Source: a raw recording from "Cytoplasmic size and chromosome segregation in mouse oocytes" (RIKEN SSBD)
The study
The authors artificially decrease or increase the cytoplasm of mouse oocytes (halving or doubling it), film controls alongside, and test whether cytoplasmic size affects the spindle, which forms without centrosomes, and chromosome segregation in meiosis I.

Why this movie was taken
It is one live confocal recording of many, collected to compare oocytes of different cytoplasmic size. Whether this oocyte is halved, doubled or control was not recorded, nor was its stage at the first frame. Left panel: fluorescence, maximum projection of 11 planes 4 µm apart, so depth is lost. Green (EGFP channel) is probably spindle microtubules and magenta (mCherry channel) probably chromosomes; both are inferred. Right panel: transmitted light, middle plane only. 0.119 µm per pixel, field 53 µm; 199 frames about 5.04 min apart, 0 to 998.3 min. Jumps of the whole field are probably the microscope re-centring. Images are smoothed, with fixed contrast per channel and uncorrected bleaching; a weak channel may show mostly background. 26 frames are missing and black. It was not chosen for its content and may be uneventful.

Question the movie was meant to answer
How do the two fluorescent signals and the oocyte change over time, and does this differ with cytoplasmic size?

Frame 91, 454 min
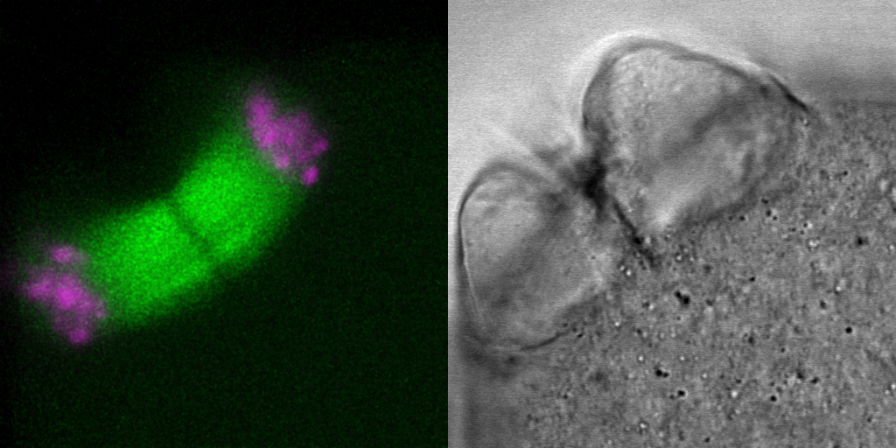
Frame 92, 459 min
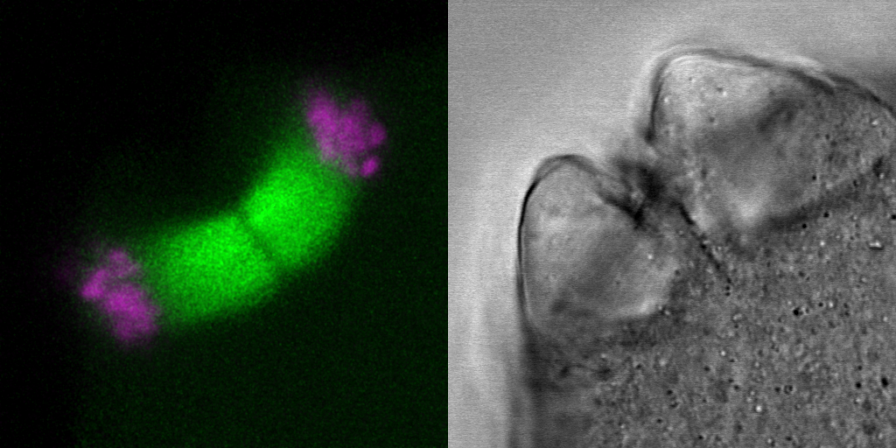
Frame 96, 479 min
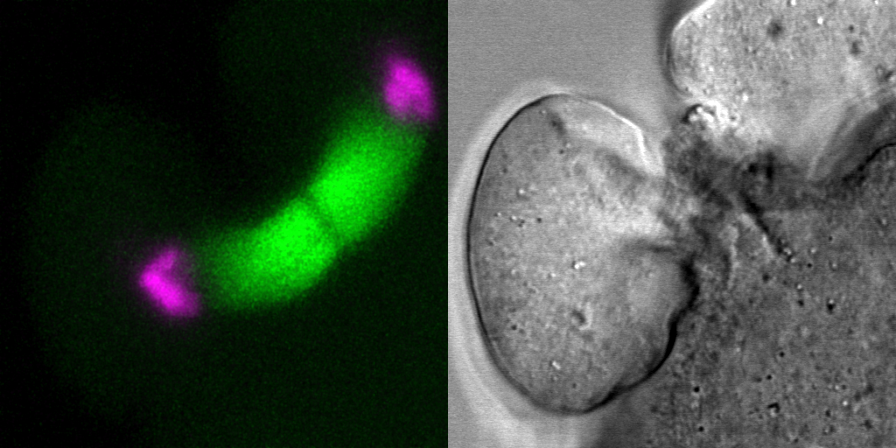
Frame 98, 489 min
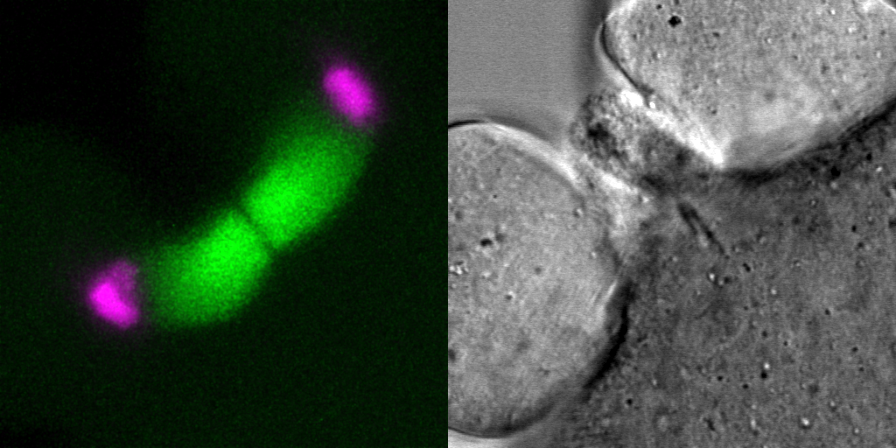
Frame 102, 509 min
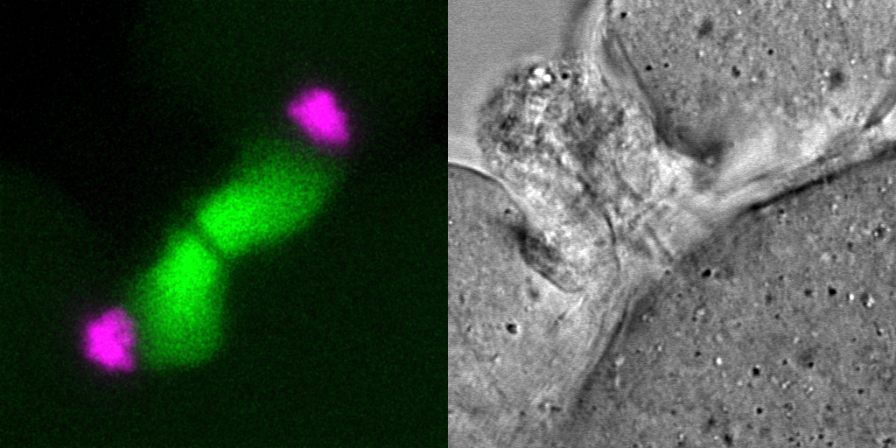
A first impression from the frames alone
An anaphase parallel to the cortex raises two lobes, yet ends with one polar body, leaving the second lobe unaccounted for. Seen: after anaphase parallel to the surface, both chromosome sets lie beneath large lobes (454–489 min). By 529 min one set projects inside the main-body edge, and at 545 min one set is in the main body and the other in a bounded lobe. Inference: the choice of which set to expel may be made after anaphase, through competition between two chromatin-induced cortical domains. One set may have moved from lobe to main body, or may always have lain below its lobe in the main cytoplasm. The second lobe could have been resorbed, rotated out of view, or cut off as a third compartment without chromosomes. Known work stresses spindle position before anaphase; late correction by lobe competition would be less familiar.

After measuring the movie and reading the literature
Two egg bulges form, one becomes polar body
In one filmed mouse egg, a large bulge rose beside each of the two separating chromosome sets, and over about an hour and a half one bulge became an oversized polar body while the other set came to lie in the main egg; what became of the second bulge was not seen.

Two decisive tests could not be run: a 3D outline of lobe and body, and a view of the second lobe to its end. The fluorescence is a projection and the field moves away. What follows is one oocyte.

An oocyte normally gives away one chromosome set in a small polar body. Here anaphase I began nearly parallel to the visible surface between frames 88 and 89 (about 440 min). The sets moved 37-38 um apart, the surface sank over the midzone, and by 475-490 min a large lobe stood beside each set, in transmitted light and in diffuse green.

In the overlay, the lower-left set falls inside the left-lobe outline at 479-509 min, on the boundary at 514-524 min, and within the main body from 529 min, where a clear area matching the spindle appears. The other set is left in a compartment about 40 um wide, an oversized polar body. The axis turns in the image from 31 to 66 degrees, then falls back to 51-54; whole-cell rolling is included.

The left lobe can be followed to about 529 min. Later the visible body edge is smooth and no third compartment is in view. Resorption is the best reading (about 65%). A fold over continuous cytoplasm, with a change of plane or rolling, remains a serious rival (about 25%): projection could make the set seem to lie in the lobe, and local granule contrast did not settle it.

Two large lobes were seen in 1 of 3 anaphases. L44 showed brief shallow bulges on both sides of the midzone; L11 did not. In both, anaphase began oblique or parallel and turned within 25-30 min so that one set left. L35 showed no anaphase in the frames viewed.

The process is largely known. In activated meiosis II oocytes two protrusions form, symmetry breaks stochastically, the spindle rotates, and the protrusion over the retained set collapses (PMC8448345). In meiosis I, non-perpendicular cortical spindles can be corrected after anaphase onset if one pole anchors and protrudes (PMC6168559). Slow long spindles give broad bulges and large polar bodies (PMC7341875). What is left as new is one meiosis I example with two large lobes, each appearing to hold a set. The source abstract does not mention it; the full paper was not available.

Competition between the lobes as a cause is untested, since no actin or membrane marker was imaged. The size group was not recorded, so no link to cytoplasmic size is claimed.

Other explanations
1) The retained set always lay in main cytoplasm, and the left lobe was a fold overlying it, or the cell rolled or the focal plane changed: about 25%. The projection could produce the apparent containment, and a shift of plane the apparent crossing. Against it: the lobe boundary runs sharply beside the set at 97-101 and the clear area appears in the body over several frames.
2) The left lobe was cut off as a chromosome-free third compartment: about 7%. Its end is out of view; no such compartment is seen in the part still imaged at 109-130.
3) A broad furrow cut off a large piece, as with long slow spindles or Mos depletion. This may explain the polar body's size and can be combined with either reading.
4) Splice or repeat artefact: under 3%. Display scaling cannot make the lobes, which are also plain in transmitted light.

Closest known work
Nearest: PMC8448345 (opened): activated meiosis II oocytes; two protrusions over the two DNA clusters, stochastic symmetry breaking, rotation, collapse of the protrusion over the internalised cluster at 35-45 min. Same: order of events and outcome. Differs: meiosis II, faster.
PMC6168559 (opened): meiosis I; non-perpendicular cortical spindles in untreated oocytes divide near-symmetrically unless one pole anchors after anaphase onset and protrudes (n = 13). Same: late correction in meiosis I. Differs: no pair of large protrusions in the passages read. It calls the two meiosis II protrusions empty at first.
PMC7341875 (opened): long slow spindles, broad bulges and large polar bodies in Nampt-depleted oocytes. Differs: treated cells, no second lobe lost in the passages read.
PMC3690527 (opened): Cdc42-GTP in both meiosis II protrusions, a single one remaining later; one cap in meiosis I.
PMC3179692 (opened): cap protrusion and one-sided midzone furrow in activated meiosis II eggs.
What is left as new: one meiosis I example with two large lobes, each appearing to hold a set.

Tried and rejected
Repeated or spliced frames: none found. Following the left lobe by aligning frames on the chromosome midpoint: it leaves the field first. Local granule contrast at the retained set: 14.4-26.0 with no trend, so it does not decide the compartment. Apparent oocyte diameters from circle fits: 61-73 um (main), 56-61 (L11), 55-62 (L44), 52-60 (L35); in this movie the value rises from about 61 to 72 before anaphase, so it depends on depth or field and only hints at a larger cell. Chromosome intensity ratio of the two sets: 0.89-1.07 at frames 89-105, then 1.08-1.46 at 106-113, when sets spread or reach the field edge; equal segregation is therefore not established.

